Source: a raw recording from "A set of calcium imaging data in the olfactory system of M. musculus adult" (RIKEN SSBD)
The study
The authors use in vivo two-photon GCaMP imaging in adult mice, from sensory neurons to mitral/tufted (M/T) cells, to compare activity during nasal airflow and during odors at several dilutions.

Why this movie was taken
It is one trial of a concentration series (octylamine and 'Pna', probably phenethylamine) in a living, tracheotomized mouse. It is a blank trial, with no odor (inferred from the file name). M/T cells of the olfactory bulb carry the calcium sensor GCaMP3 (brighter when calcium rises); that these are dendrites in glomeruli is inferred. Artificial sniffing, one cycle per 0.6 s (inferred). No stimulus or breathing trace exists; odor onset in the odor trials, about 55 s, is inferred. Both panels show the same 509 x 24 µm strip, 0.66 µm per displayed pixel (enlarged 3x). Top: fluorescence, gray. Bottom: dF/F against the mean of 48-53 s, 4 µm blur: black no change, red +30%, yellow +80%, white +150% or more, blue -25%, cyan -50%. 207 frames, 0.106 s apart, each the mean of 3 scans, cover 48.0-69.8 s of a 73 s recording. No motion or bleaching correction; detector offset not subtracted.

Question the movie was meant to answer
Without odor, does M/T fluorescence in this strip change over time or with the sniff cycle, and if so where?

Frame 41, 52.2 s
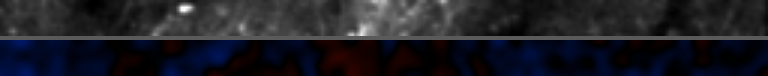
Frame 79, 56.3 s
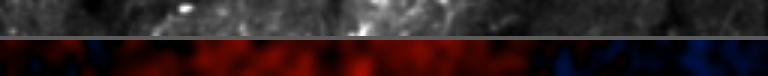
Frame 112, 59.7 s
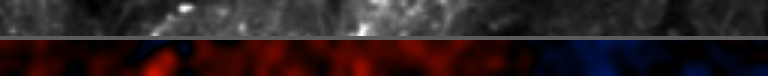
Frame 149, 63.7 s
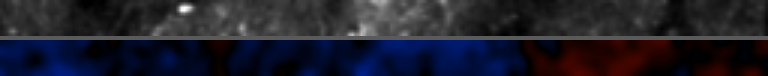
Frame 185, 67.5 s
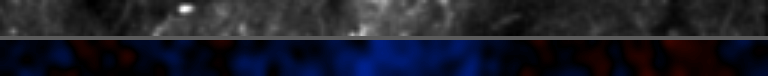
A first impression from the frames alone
A nominally odorless trial gives a strong response with the timing of an odor trial. Seen: M/T GCaMP3 signal in two zones rises abruptly at about 55.3 s, crests near 35% at 56.6 s, and collapses near 61.5 s. The kymograph shows abrupt edges at both times, with the 0.6 s rhythm continuing. From the notes: these times match odor-driven signals on the same strip (onset 55.0-55.4 s, collapse 61.5-61.9 s). Inference: an external event timed by the odor line drives this blank. It could be a step in airflow or pressure sensed mechanically, or trace odor. The zone with the strongest sniff rhythm responds most, which favours airflow. If so, some 'odor' responses of this zone in other trials contain an airflow part. The blank label itself is inferred from the file name.

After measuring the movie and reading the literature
An odorless trial responds on the odor schedule
In one mouse trial labelled as having no odor, three of five measured zones of the smell centre brightened when odor arrives in four other trials and dimmed when it ends, so something was probably delivered, but the movie cannot say whether it was a trace smell, solvent, a mislabelled odor or changed air flow.

What cannot be tested comes first: there is one blank trial, no second blank, no valve or flow trace and no log. The cause is therefore untested.

In this trial, labelled odorless, the mitral/tufted signal leaves its resting rhythm. The central zone C passes 4 SD at 55.42 s, crests at 31% at 56.6 s, adapts to about half, and drops below baseline near 61.5 s. B follows at 20% and A weakly at 11%: 3 of 5 zones, and 21 of 32 bins, step both up and down. D and E stay flat apart from a one-sniff blip in E. Four of four odor trials on the strip switch at the same times. Motion, focus, duplicated frames, saturation and the preparation of the panels do not explain a step confined to part of the strip. The first reader's observation stands, with the remarks that it is modest beside the odor responses (49-111% in their best zones) and that it is not a plateau.

That an event tied to the odor line drove it is a strong inference. What the event was is open. The reader favoured airflow because the zone with the strongest rhythm responds most. The map does follow the sniff rhythm (r 0.81; R2 0.63, against 0.47 for the two odors together). But the advantage over the 'Pna' map is not reliable, and resting brightness predicts the blank map better still (0.86); with brightness removed the two tie at 0.47 and 0.46. Moreover D and E have as much rhythm as A and B and no sustained response. Against my own preference, weak chemical carry-over or vehicle, neither tested odor's map fits, and the onset is only slightly slower than in odor trials. I put chemical at 45%, airflow at 33% and mislabelling or a faint series odor at 17%. Sniff phase does not separate them.

The corollary, that odor responses contain this airflow part, is not supported in additive form: in 3 of 4 odor trials some zone responds less than in the blank, C in octylamine 1:300 and 1:2700 and part of B in 'Pna'. Inhibition could mask it.

The nearest opened paper (PMC3027679) shows that odorless airflow alters 12 of 45 mitral/tufted cells, but that its blanks gave no response. Incomplete clearance and flow matching are also documented concerns. What is left as new is one responding blank, useful as a warning about this series' zero point. The probable source paper could not be read. Decisive tests: further blanks, a shifted valve time, matched flow, clean tubing and a photoionization trace.

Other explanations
1. Airflow or pressure step at valve switching, about 33%. For: the blank map follows the sniff-rhythm map (r 0.81, above 31 of 31 shifted versions; best single fit, R2 0.63); rhythm amplitude in C rises about 26% with unchanged phase; airflow on/off altered 12 of 45 M/T cells in PMC3027679. Against: response per unit rhythm is about 3.5-9 in B, 2.8 in C, 0 in D and E. The map evidence is weak: the advantage over 'Pna' is not reliable (difference in r 0.19, interval -0.11 to 0.67); the blank map follows resting brightness even better (r 0.86), and with brightness removed rhythm and 'Pna' tie (0.47 and 0.46). Phase does not decide: 'Pna' drives C without shifting it.
2. Mislabelled odor trial or very weak dose of a series odor, about 17%. For: timing, adaptation, undershoot. Against: pattern as above. The blank label is only from a file name.
3. Spontaneous or brain-state change, about 3%. Against: steps about 13-15 SD at both odor times, though that null has few independent windows. Zone D does show isolated one-sniff events.
4. Motion, focus, laser or detector, or data preparation, about 2%. Against: checks and flat D and E.
5. The reader's corollary, a fixed airflow part added to odor responses: additive form counters 3 of 4 odor trials. C in the blank (21-25% per bin) exceeds C in octylamine 1:300 and 1:2700 (8-13%), and three to four B bins exceed 'Pna'; octylamine 1:8100 shows no such bin. Masking by inhibition is not excluded.

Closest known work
Nearest: PMC3027679 (opened). Rat, double tracheotomy, imposed nasal airflow. Same: deodorized airflow on/off changes activity, in 12 of 45 M/T cells. Differs: electrophysiology, and their blank trials never gave a response. Left as new: only that this blank does respond, on the odor schedule, in 3 of 5 zones.
PMC6597857 (opened): mouse, artificial inhalation, two-photon. Clean-air responses in 22 of 231 superficial tufted and 0 of 89 mitral cells; transients after odor put down to incomplete clearance. No valve-timed blank step in the passages read.
PMC7378796 (opened): exchange and odor flows matched to avoid a tactile component, lines flushed to limit contamination; both rivals are standard concerns.
PMC12506969 (opened): airflow discrimination, bulbar interneuron responses; summarizes Iwata 2017 as phase unchanged by flow rate and shifted by odor.
PMC13116878 (opened): airflow and, slightly, ambient odor shape basal glomerular activity; no valve-timed response in the passages read.
PMC8127944 (opened): plume and flow; no blank response in the passages read.
PMC6596515 (Wu 2017): attempted, not in the collection.

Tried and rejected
Lateral drift, duplicated frames, saturation and focus change (bright spot and sharpness): none found that could explain it.
Could preparation create it? The 48-53 s baseline, 4 µm blur, 3-scan mean and colour ramp are applied alike to all columns, so they cannot give a step in 3 zones and not in 2; the gray panel shows the same. The unsubtracted detector offset does lower dF/F in dim zones (D, E) and can inflate map correlations (brightness r 0.86), so absence in D and E is a relative statement, though both do show their rhythm. The excerpt omits 0-48 s, so earlier events of this kind cannot be excluded. The slow decline of A after 62 s may include drift.
My earlier reading that B needs two and A about four sniffs, as an argument against flow, was overstated: half maximum falls in the second sniff (B, C) and third (A), against first or second for these zones in odor trials.
Map preference for airflow over 'Pna': not reliable. Phase as a test of flow against odor: does not discriminate. Offset event in D at 61.46 s: 9.4% against 8.3% elsewhere in that trial, not treated as real. A script crashed at a check and was rerun as a check.

